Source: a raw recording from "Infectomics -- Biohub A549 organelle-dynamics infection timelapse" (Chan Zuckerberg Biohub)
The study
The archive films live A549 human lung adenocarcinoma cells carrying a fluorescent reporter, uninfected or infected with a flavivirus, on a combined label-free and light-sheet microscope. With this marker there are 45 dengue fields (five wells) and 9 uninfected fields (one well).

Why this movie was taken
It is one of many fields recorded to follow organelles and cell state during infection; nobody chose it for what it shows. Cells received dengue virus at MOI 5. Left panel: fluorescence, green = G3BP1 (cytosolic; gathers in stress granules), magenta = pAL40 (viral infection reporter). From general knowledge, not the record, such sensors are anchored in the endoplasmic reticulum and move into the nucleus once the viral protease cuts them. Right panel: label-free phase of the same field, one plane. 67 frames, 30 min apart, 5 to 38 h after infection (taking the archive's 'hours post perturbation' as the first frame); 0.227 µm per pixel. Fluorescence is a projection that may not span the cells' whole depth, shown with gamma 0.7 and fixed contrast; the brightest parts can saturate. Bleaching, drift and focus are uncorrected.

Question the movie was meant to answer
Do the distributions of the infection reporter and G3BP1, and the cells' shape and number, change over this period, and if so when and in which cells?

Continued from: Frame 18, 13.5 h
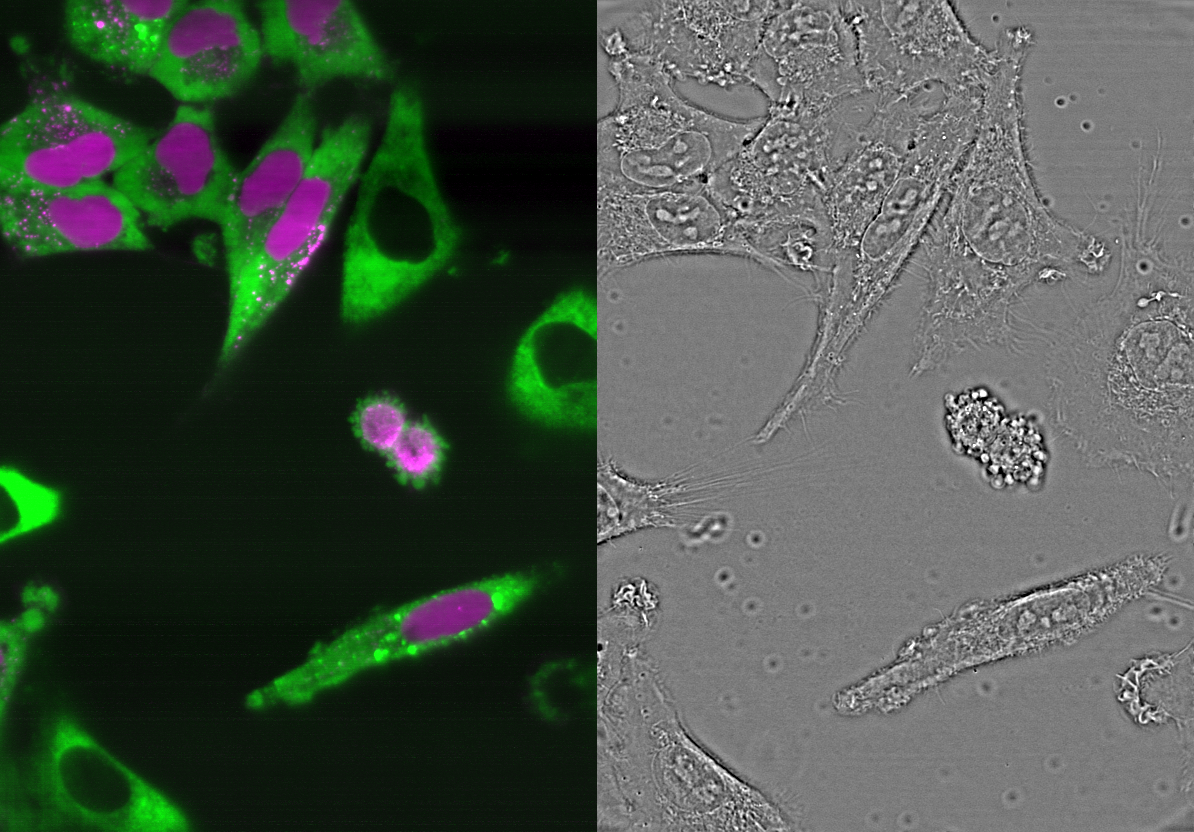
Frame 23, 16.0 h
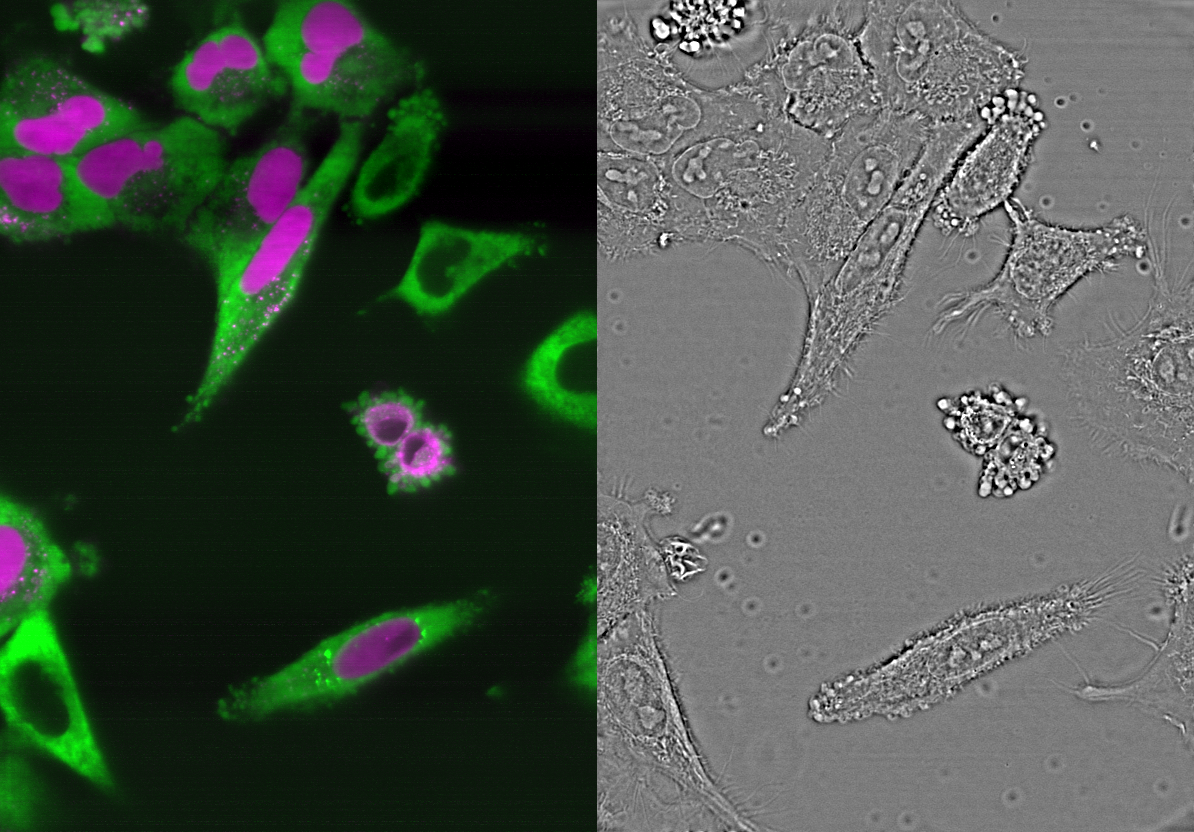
Nuclear pAL40 strengthens across the cluster, typically reaching about five times the nearby cytoplasm, while in uninfected fields of this experiment it stays near parity; protease activity is now the best reading for these cells. The long-nucleus cell brightens too. Its puncta shrink and disperse, but puncta also dwindle without virus, so that loss is not a cleavage sign. Several nuclei become bean-shaped or lobed, with a faint pAL40 haze in the hollow of at least two, where G3BP1 is reduced. Flaviviruses can gather ER beside the nucleus (PMC10754076), but uninfected nuclei here are lobed just as often, with pAL40 in their hollows, so Golgi or ordinary ER is as likely as a viral factory.

One cluster cell assembles round G3BP1 bodies at 14.5 h, with more at 15 h, then clears them by 15.5 h. Such rapid reversal fits transient stress granules. The elongated cell's bodies shrink to perinuclear foci, favouring condensates over ruffles.

The pAL40-poor cell beside the cluster is rounded in mitosis at 15 h, splits by 15.5 h and respreads by 16 h, its daughters still tethered. Lacking reporter, they cannot report infection.

The blebbing pair again shows pAL40 rims around hollows lacking both markers: vacuoles, or nuclei still without cut reporter. A rounded, blebbing cell also appears at the upper edge.

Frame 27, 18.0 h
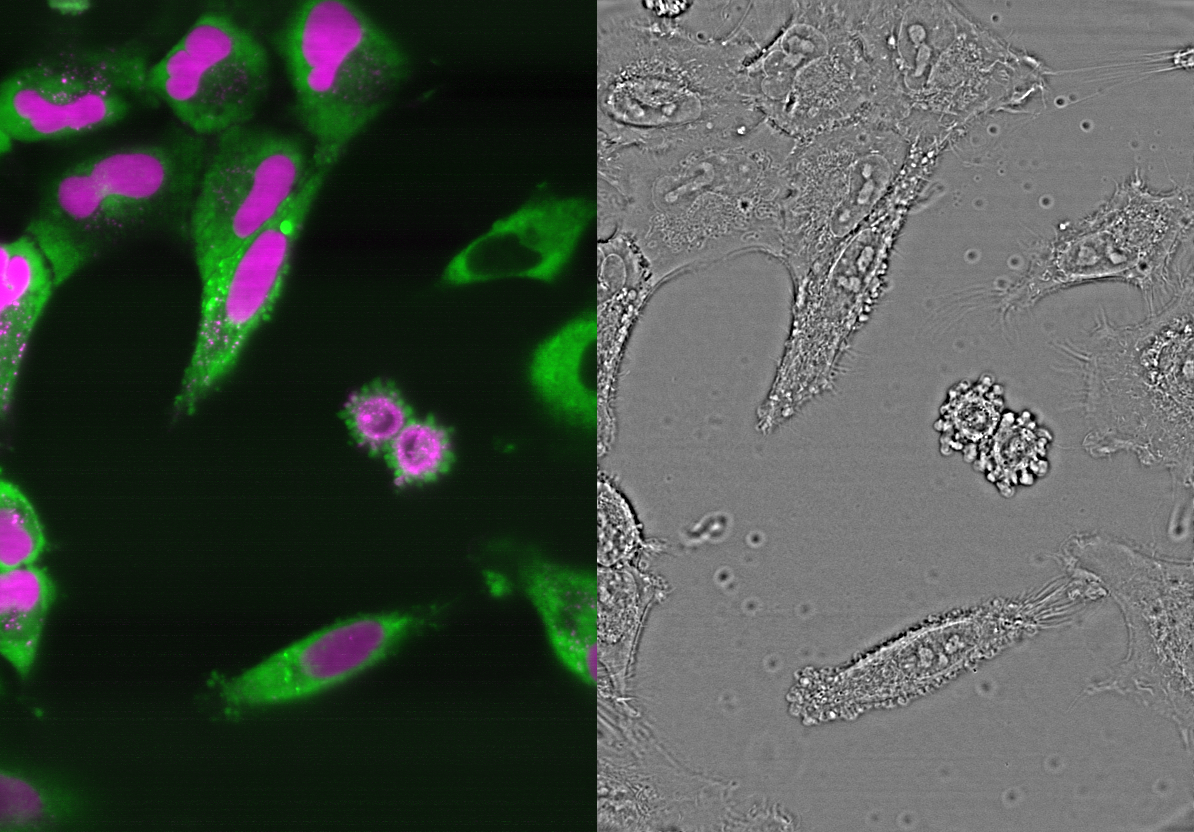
The cell with the long nucleus, which has strong nuclear pAL40, mounts a transient stress-granule response. Its G3BP1, diffuse at 16 h, condenses by 16.5 h into many round bodies flanking the nucleus while the upper process dims, as recruitment from the cytosol predicts. By 17 to 17.5 h the bodies are fewer and some are larger, suggesting fusion, and by 18 h one prominent body remains as diffuse G3BP1 recovers. Viral dsRNA activating PKR could briefly block translation, but other stresses could too. The elongated cell's foci also fade.

At the field's left edge, a cell with nuclear pAL40 rounds at 17 h, probably in mitosis, and divides by 17.5 h; both daughters' nuclei are bright by 18 h. A soluble reporter pool therefore refills nuclei quickly, and its presence does not block division. Nuclear lobing deepens in one cluster cell, with pAL40 haze at the nuclear waist.

The pAL40-poor sisters stretch their bridge at 16.5 h and separate by 17 h, suggesting abscission or rupture. The blebbing pair persists.

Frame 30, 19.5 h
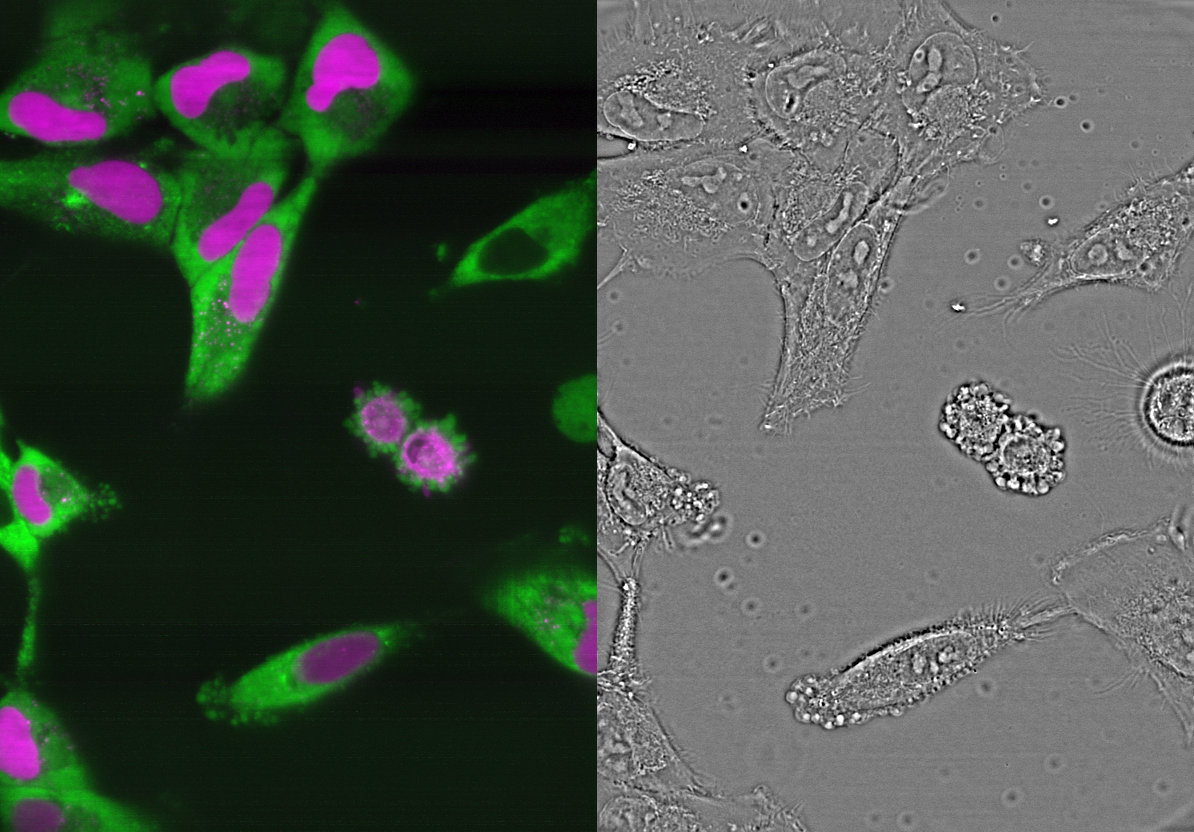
The long-nucleus cell finishes its stress response. Its last prominent G3BP1 body shrinks by 18.5 h and is gone by 19 h, leaving diffuse G3BP1, and its tip broadens by 19.5 h. Formation and clearance took about 2.5 h, so any translation block was probably temporary.

The left-edge daughters separate by 18.5 h. The lower migrates away, leaving a thin G3BP1-containing strand by 19.5 h, while the upper blebs into open space. By 19 h the upper's nucleus curves around a G3BP1-poor hollow with pAL40 haze, like several cluster nuclei. Daughters in uninfected fields curve their nuclei around pAL40-rich hollows in the same way soon after division, so Golgi or ER returning to its normal place can explain it without viral remodelling. The deeply bilobed cluster nucleus becomes oval by 18.5 h, so that indentation was reversible or depended on viewing angle.

A pAL40-poor cell at the opposite edge retracts at 19 h and is spherical by 19.5 h, with radiating retraction fibres and G3BP1 throughout, probably entering mitosis. The blebbing pair persists.

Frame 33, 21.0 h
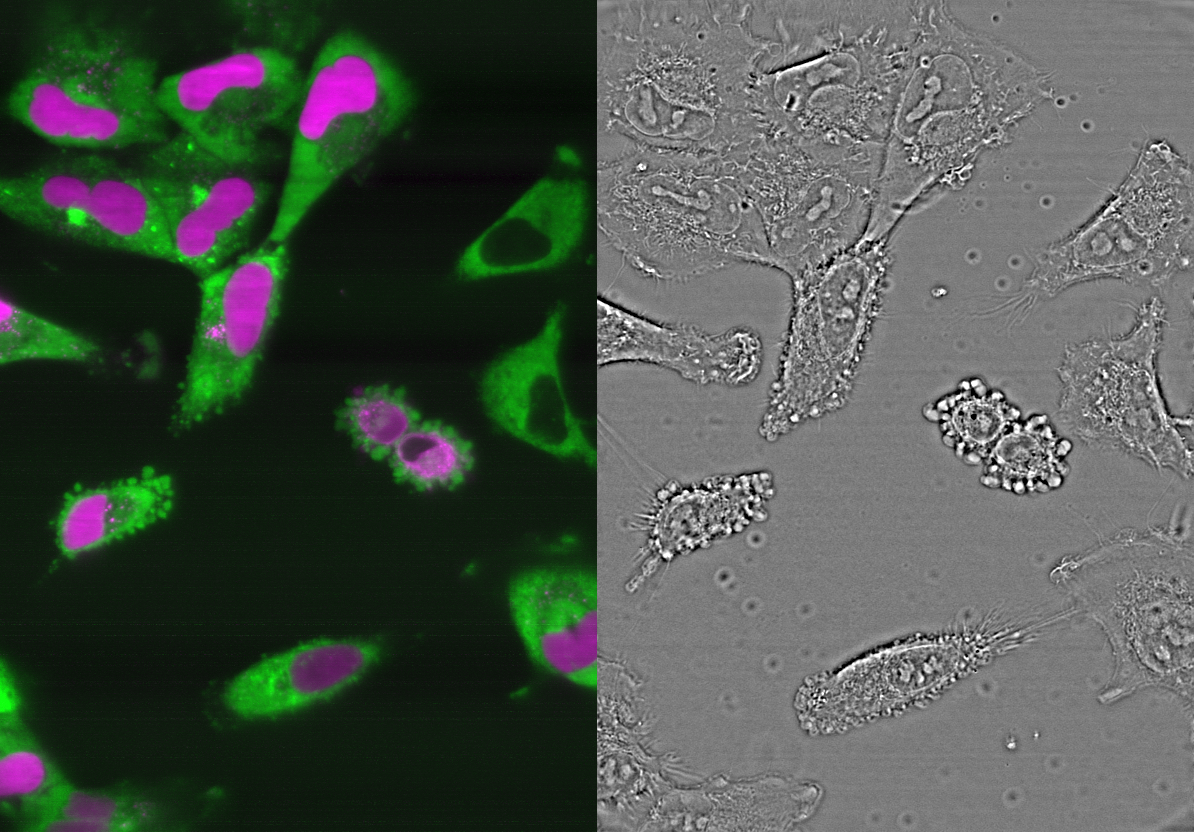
G3BP1 condensation now spreads to another cluster cell and settles beside lobed nuclei. The cell just above the long-nucleus cell assembles scattered small G3BP1 bodies by 20 h. By 21 h they are fewer, and an irregular patch lies at its nuclear waist, perhaps through granule fusion or transport. Its neighbour's nucleus goes from oval to deeply bilobed by 20.5 h around a G3BP1 clump that persists throughout, unlike the earlier transient granules. A long-lived condensate or aggregate, perhaps at a virus-altered perinuclear site, could explain this; the clump need not cause the indentation.

The long-nucleus cell retracts its upper process and bristles with small blebs by 21 h, while its pAL40 puncta gather beside the nucleus, possibly at the Golgi or lysosomes. The upper left-edge daughter detaches from its neighbours and contracts, blebbing but still polarised.

The spherical pAL40-poor cell was in mitosis: two bodies appear by 20 h, and one daughter respreads with a nucleus by 20.5 h. In the blebbing pair, one hollow darkens and enlarges; a swelling vacuole or a nucleus turning into view could do this.

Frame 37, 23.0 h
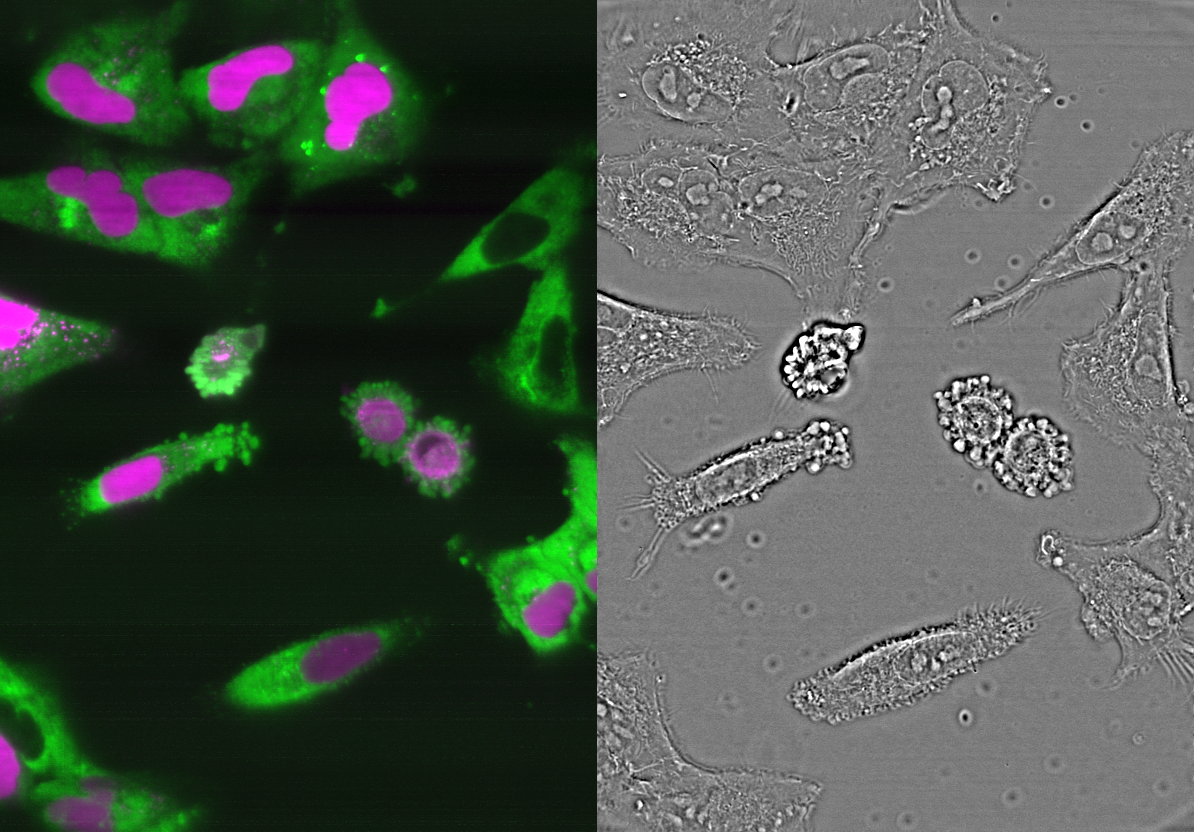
The long-nucleus cell collapses and probably dies. It is still stretched between neighbours at 22 h, but by 22.5 h it is a blebbing sphere without a clear nucleus, its pAL40 mostly scattered puncta. By 23 h it is compact and irregular, with G3BP1 retained and pAL40 in one small spot. Shrinkage and lack of a chromosome plate favour apoptosis over mitosis. Death follows strong nuclear pAL40, so this cell was probably infected, and the resolved stress response, but nothing here shows what killed it.

The neighbour above retracts its tapered process and condenses G3BP1 into small bodies by 22.5 h, then larger clusters; lost tension could be one stress. The cluster cell just above the dying one turns its nucleus sideways and its waist opens, while its G3BP1 clump persists until it loosens by 23 h, so lobing is partly mechanical.

At the right edge, a reporter cell mixes both markers at 22 h, probably in mitosis; a daughter's nucleus refills by 23 h, with a G3BP1 patch already beside it. The blebbing pair's hollow partly refills, so its darkening was not simple degeneration.

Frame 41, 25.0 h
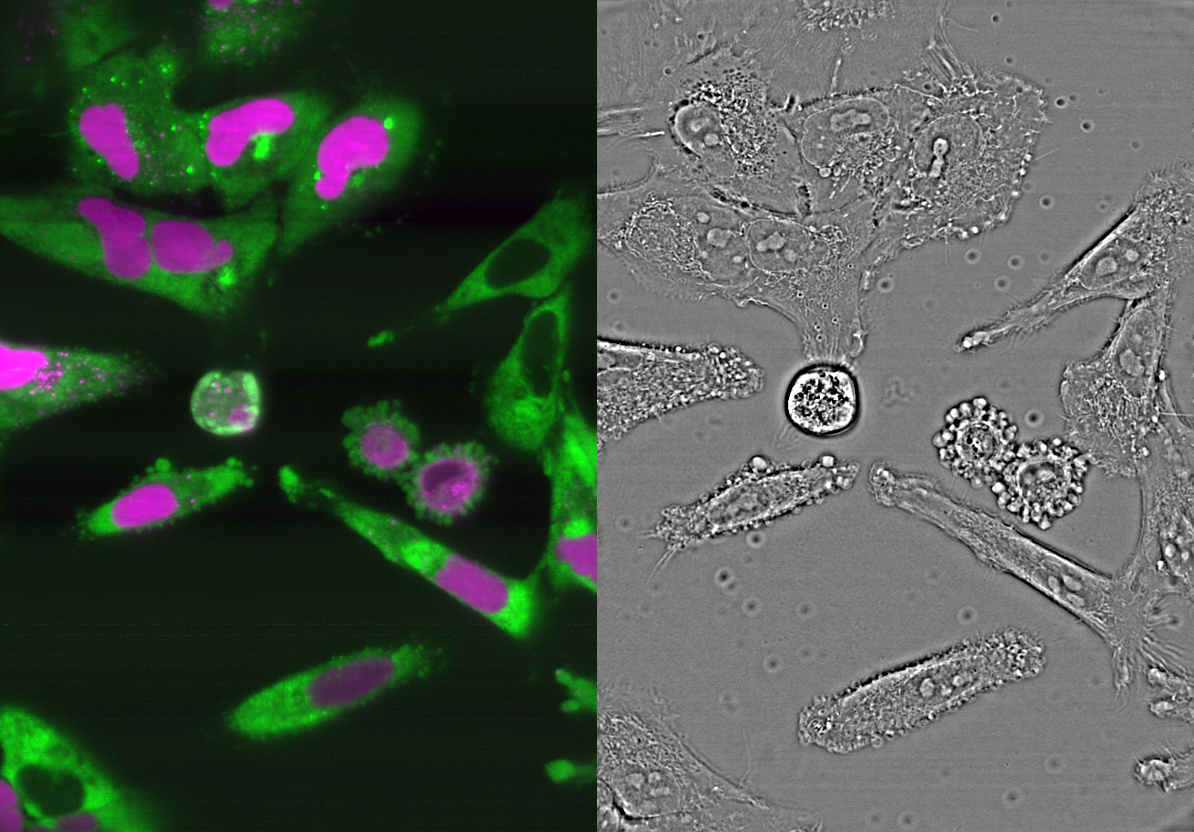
The collapsed long-nucleus cell settles into a late state without dividing. Its blebs shrink by 23.5 h, and by 24 h it is a smooth sphere with a granular interior, suggesting that cortical contractility has failed. It retains G3BP1, so gross rupture is unlikely. A compact pAL40 body appears at one side by 24.5 h and persists, perhaps a nuclear remnant; late apoptosis still fits best, but a smooth sphere here once preceded apparent division.

G3BP1 condensation shifts among cluster cells. The lower-left cell's clump disperses by 24 h, while its neighbour's tightens below a nucleus that grows a bud. A compact clump forms in the hollow of the upper middle nucleus, and scattered bodies appear in the upper-left cell by 25 h, so stress responses are asynchronous.

The spindle-shaped pAL40-bright cell smooths at 24 h, blebs all over at 24.5 h, then partly recovers, so blebbing is reversible. The right-edge reporter cell extends a long process inward, still motile, with its G3BP1 patch staying beside the nucleus. The blebbing pair persists.

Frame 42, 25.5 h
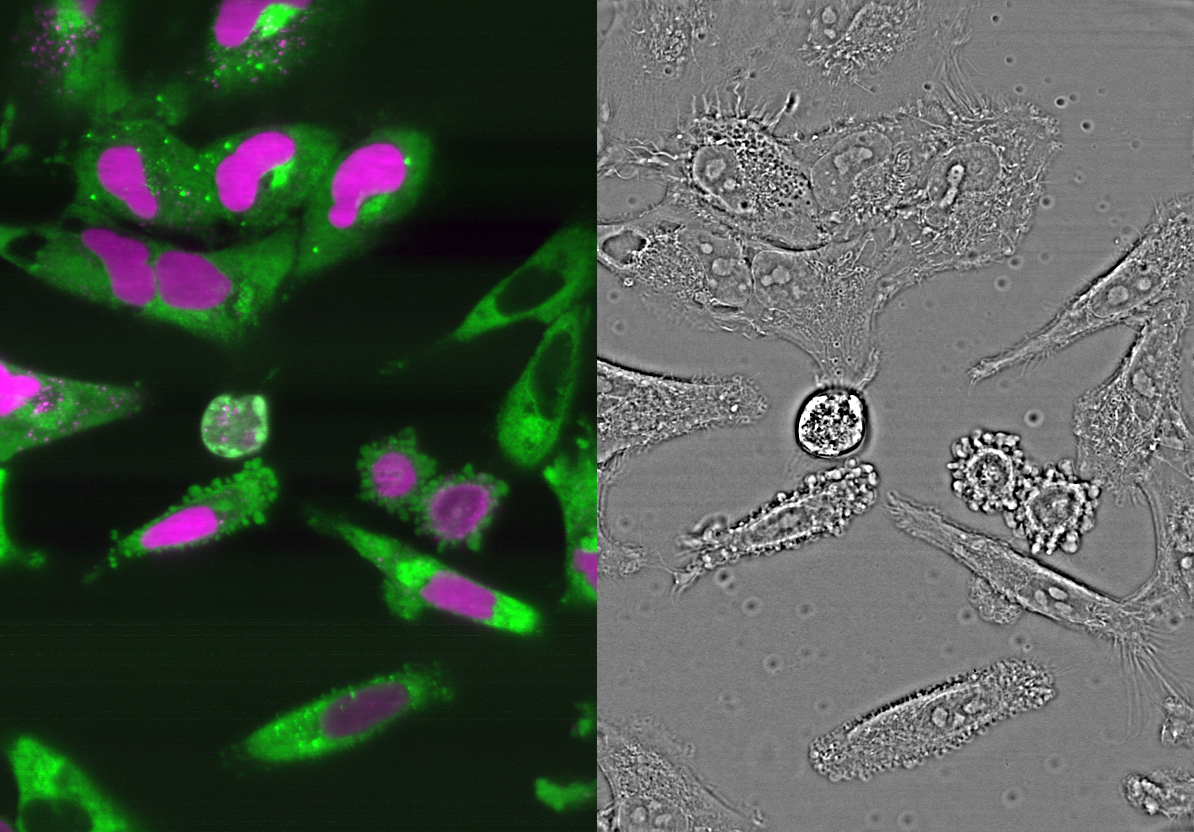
G3BP1 keeps redistributing between sites beside cluster nuclei, and nuclear shape changes with it in one cell. In the lower pair, the right nucleus loses its bud and becomes a smooth oval while the tight G3BP1 clump next to it loosens into a granular patch. Clump and bud may share a cause, such as local cytoskeletal force, though a turn of the nucleus could also hide the bud. The upper-right cell now gathers a diffuse G3BP1 patch in its nuclear hollow, while the upper-middle clump and the upper-left cell's scattered bodies persist, so condensate turnover remains unsynchronised. The upper-left cell also looks more vesicular in phase, with spiky retraction fibres along its free edge, suggesting contraction or stress.

The spindle-shaped cell blebs vigorously again, especially at the end facing the sphere, so its recovery was brief. The elongated reporter cell nearby puts out a side lobe. The sphere retains G3BP1 but its compact pAL40 body fades, which fits continuing degradation or rotation. In the blebbing pair, the hollow fills further, again arguing against simple progressive degeneration.

